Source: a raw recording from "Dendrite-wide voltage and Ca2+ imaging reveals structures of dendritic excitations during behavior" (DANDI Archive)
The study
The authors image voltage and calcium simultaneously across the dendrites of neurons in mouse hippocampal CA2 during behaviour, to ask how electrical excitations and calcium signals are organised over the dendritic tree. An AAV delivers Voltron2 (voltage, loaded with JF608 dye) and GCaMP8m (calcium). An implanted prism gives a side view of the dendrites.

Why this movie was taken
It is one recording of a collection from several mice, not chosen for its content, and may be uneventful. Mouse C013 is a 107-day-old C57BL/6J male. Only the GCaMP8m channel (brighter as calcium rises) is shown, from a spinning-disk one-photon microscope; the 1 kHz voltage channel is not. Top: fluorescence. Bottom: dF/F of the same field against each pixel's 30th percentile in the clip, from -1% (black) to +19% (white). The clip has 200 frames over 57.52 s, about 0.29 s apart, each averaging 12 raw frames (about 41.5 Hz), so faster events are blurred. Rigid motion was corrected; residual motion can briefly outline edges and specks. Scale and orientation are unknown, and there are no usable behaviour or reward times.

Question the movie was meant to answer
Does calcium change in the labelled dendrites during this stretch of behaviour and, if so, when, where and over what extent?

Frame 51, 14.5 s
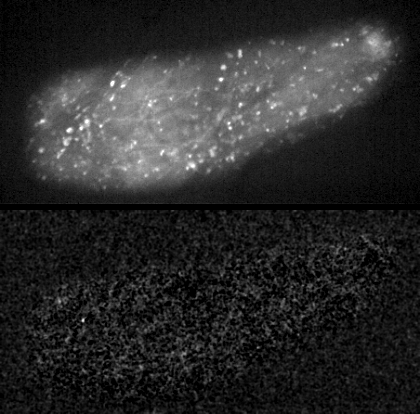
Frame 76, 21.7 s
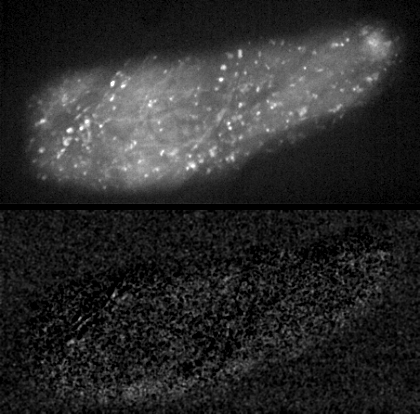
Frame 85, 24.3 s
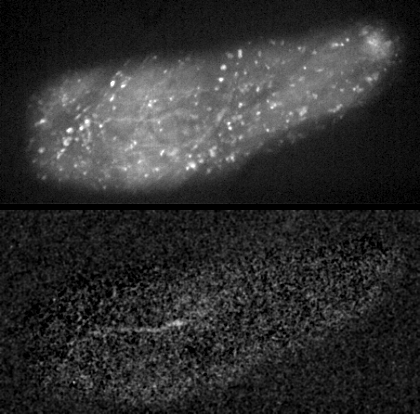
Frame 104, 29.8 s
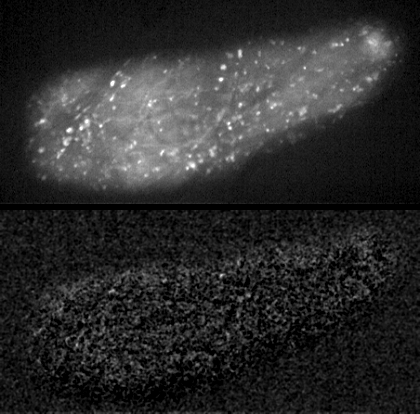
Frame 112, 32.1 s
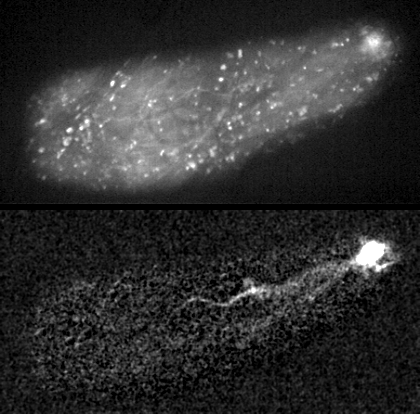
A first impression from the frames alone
Branches that fill alone appear to be reused during somatic bursting. The notes record the 14.2 s course filling with both visible somata at baseline, then refilling at 32.4 s during the first soma's burst. The 30.6 s course also fills alone, about 1.5 s before that soma bursts, and brightens again at 33.0-33.2 s. If these branches belong to the first neuron, they can generate calcium spikes or sodium-spike bursts without the soma and later join global events. CA2 dendrites can fire local spikes in slices. Ownership and any priming role are inference.

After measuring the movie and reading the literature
Two dendrite stretches light alone, then during burst
In one mouse hippocampal recording, two of three thin dendrite stretches that lit up with no clear calcium rise in the visible cell bodies lit up again in a few frames of one later burst of a nearby cell body, but whether they belong to that cell is untested.

The deciding tests come first. Branch and soma voltage, and tracing the branches to a soma in three dimensions, could not be run. Ownership and local spiking are therefore untested.

What is seen is limited but sound. Three thin courses light up while both visible somata are near baseline: frames 50, 85 and 107. Two of the three recur, each above z 4 in 2 of 16 frames in which soma A is active and in none of 184 others, leaving out their own solo frames. I traced each path only in its solo frame. The 14.2 s course returns in frame 113 (4.37%, against 4.75% when alone), and the 30.6 s course in 115 and 116 (about 3%, against 8.3%). No displaced copy of the full paths did as well in those frames. The returns in 113, 115 and 116 also appear in the upper panel with its own baseline; the weaker return in 117 does not.

Several measurements go against the reading. Frame 85's course never recurs. The 30.6 s course matches its solo profile only moderately (0.41-0.45), and the near-soma part of the 14.2 s course barely exceeds same-frame controls. Association with A's activity is weak: p is 0.025 for one course, 0.10 or 0.035 for the other with or without its solo frame, and 0.045 for all three together, from a single burst. Soma A is +3.2% at frame 107, so a single spike is not excluded. In C022 a segment fires alone in three episodes but mostly stays out of the soma's bursts. In C018 and C017, dendrites not tied to the main soma light alone and their paths also pass threshold in soma bursts, so overlap or co-activity can imitate reuse.

In favour, the soma is far below what back-propagation at the burst ratio would give, and the 14.2 s course runs toward A's trunk.

The burst frames are not uniformly global: the two courses join in different frames while soma A stays bright. Priming has no support.

Processing is unlikely to have created the paths, but averaging 12 raw frames hides order within 0.29 s and may hide single somatic spikes. The 30th-percentile baseline and 19% clipping affect size, not course. The 57 s excerpt contains one long burst, and a flat projection cannot separate touching dendrites.

The nearest paper opened, in CA3, finds local single-branch events rare in vivo; in CA2, local dendritic spikes were shown in slices. What is left as new is an unproven CA2 case of a solo branch followed into a burst.

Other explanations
1. Dendrite of another labelled neuron, out of view or with its soma out of focus, co-active with A's burst (about 40% for the 14.2 s course, 55% for the 30.6 s course). For: frame 85's course recurs in 0 of 16 A-active frames; C022's solo segment mostly does not join soma bursts; C018 frame 15 shows dendrites lit with the main soma quiet, and part of that set passes threshold again in main-soma bursts, where dendrites overlap; C017's margin-entering dendrites do the same. Against: recurrence falls only in A's active frames. Circular-shift p: 0.025 (14.2 s course); 0.10 (30.6 s course with its solo frame), 0.035 without; 0.045 for all three courses jointly. One burst makes this weak.
2. Missed small somatic activity with good back-propagation (about 10%, overlapping the first explanation). For: soma A is +3.2% at 107, and one spike could hide in a 12-frame average. Against: A's upper dendrite is dark in both solo frames (z 0.5 and -1.5).
3. Overlap with other active dendrites of A in burst frames (about 5% and 15%). Against: displaced-path controls.
4. Motion, focus or edge artefact (under 3%). Frame 107 has an edge tilt (1.6, SD 0.7), but frame 181 has a larger one and no quiet frame exceeds 1.0% on that path.
Percentages are judgements and overlap.

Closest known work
Nearest: PMC13475495 (opened at passages; CA3 pyramidal cells, soma and apical dendrites in navigation). Same: distal dendrites partly independent of the soma, local single-branch activity rare. It also cites CA1 work in which local dendritic signals are rare and can precede place fields. Differs: CA3, two-photon. Left as new: CA2, and following the same path from a solo event into a burst, with ownership unproven.
PMC6821494 (opened at passages; motor cortex): most dendritic transients coincide with global events; branch-specific ones rare.
PMC4270080 (opened at passages; CA2 slices): local dendritic sodium spikes drive output; whether cortically driven ones occur in awake CA2 was left open.
PMC12483510 (opened at one passage; CA1): cites local dendritic activity before place fields (Sheffield et al. 2017, not opened).
PMC9640570 (opening only): branch-specific dendritic spikes in PV interneurons in vivo.

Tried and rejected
- Motion, focus, duplicate frames, edge tilt: rejected.
- dF/F display processing as the source: frames 50, 107, 113, 115 and 116 reproduce in the top panel; 117 and 114 do not.
- Every solo branch is reused: rejected, 2 of 3. Margin patches in frames 152 and 185 are not clean branches.
- Frame 46 stripe resembling frames 118-120: seen by eye, below threshold, not used.
- C022 as a replicate of reuse: rejected; best match in bursts is about 6 px off, and that neighbour could mask a weak signal.
- Tests that could not be run: voltage in the branch and soma; tracing in three dimensions; more recordings of C013. The last search was refused.

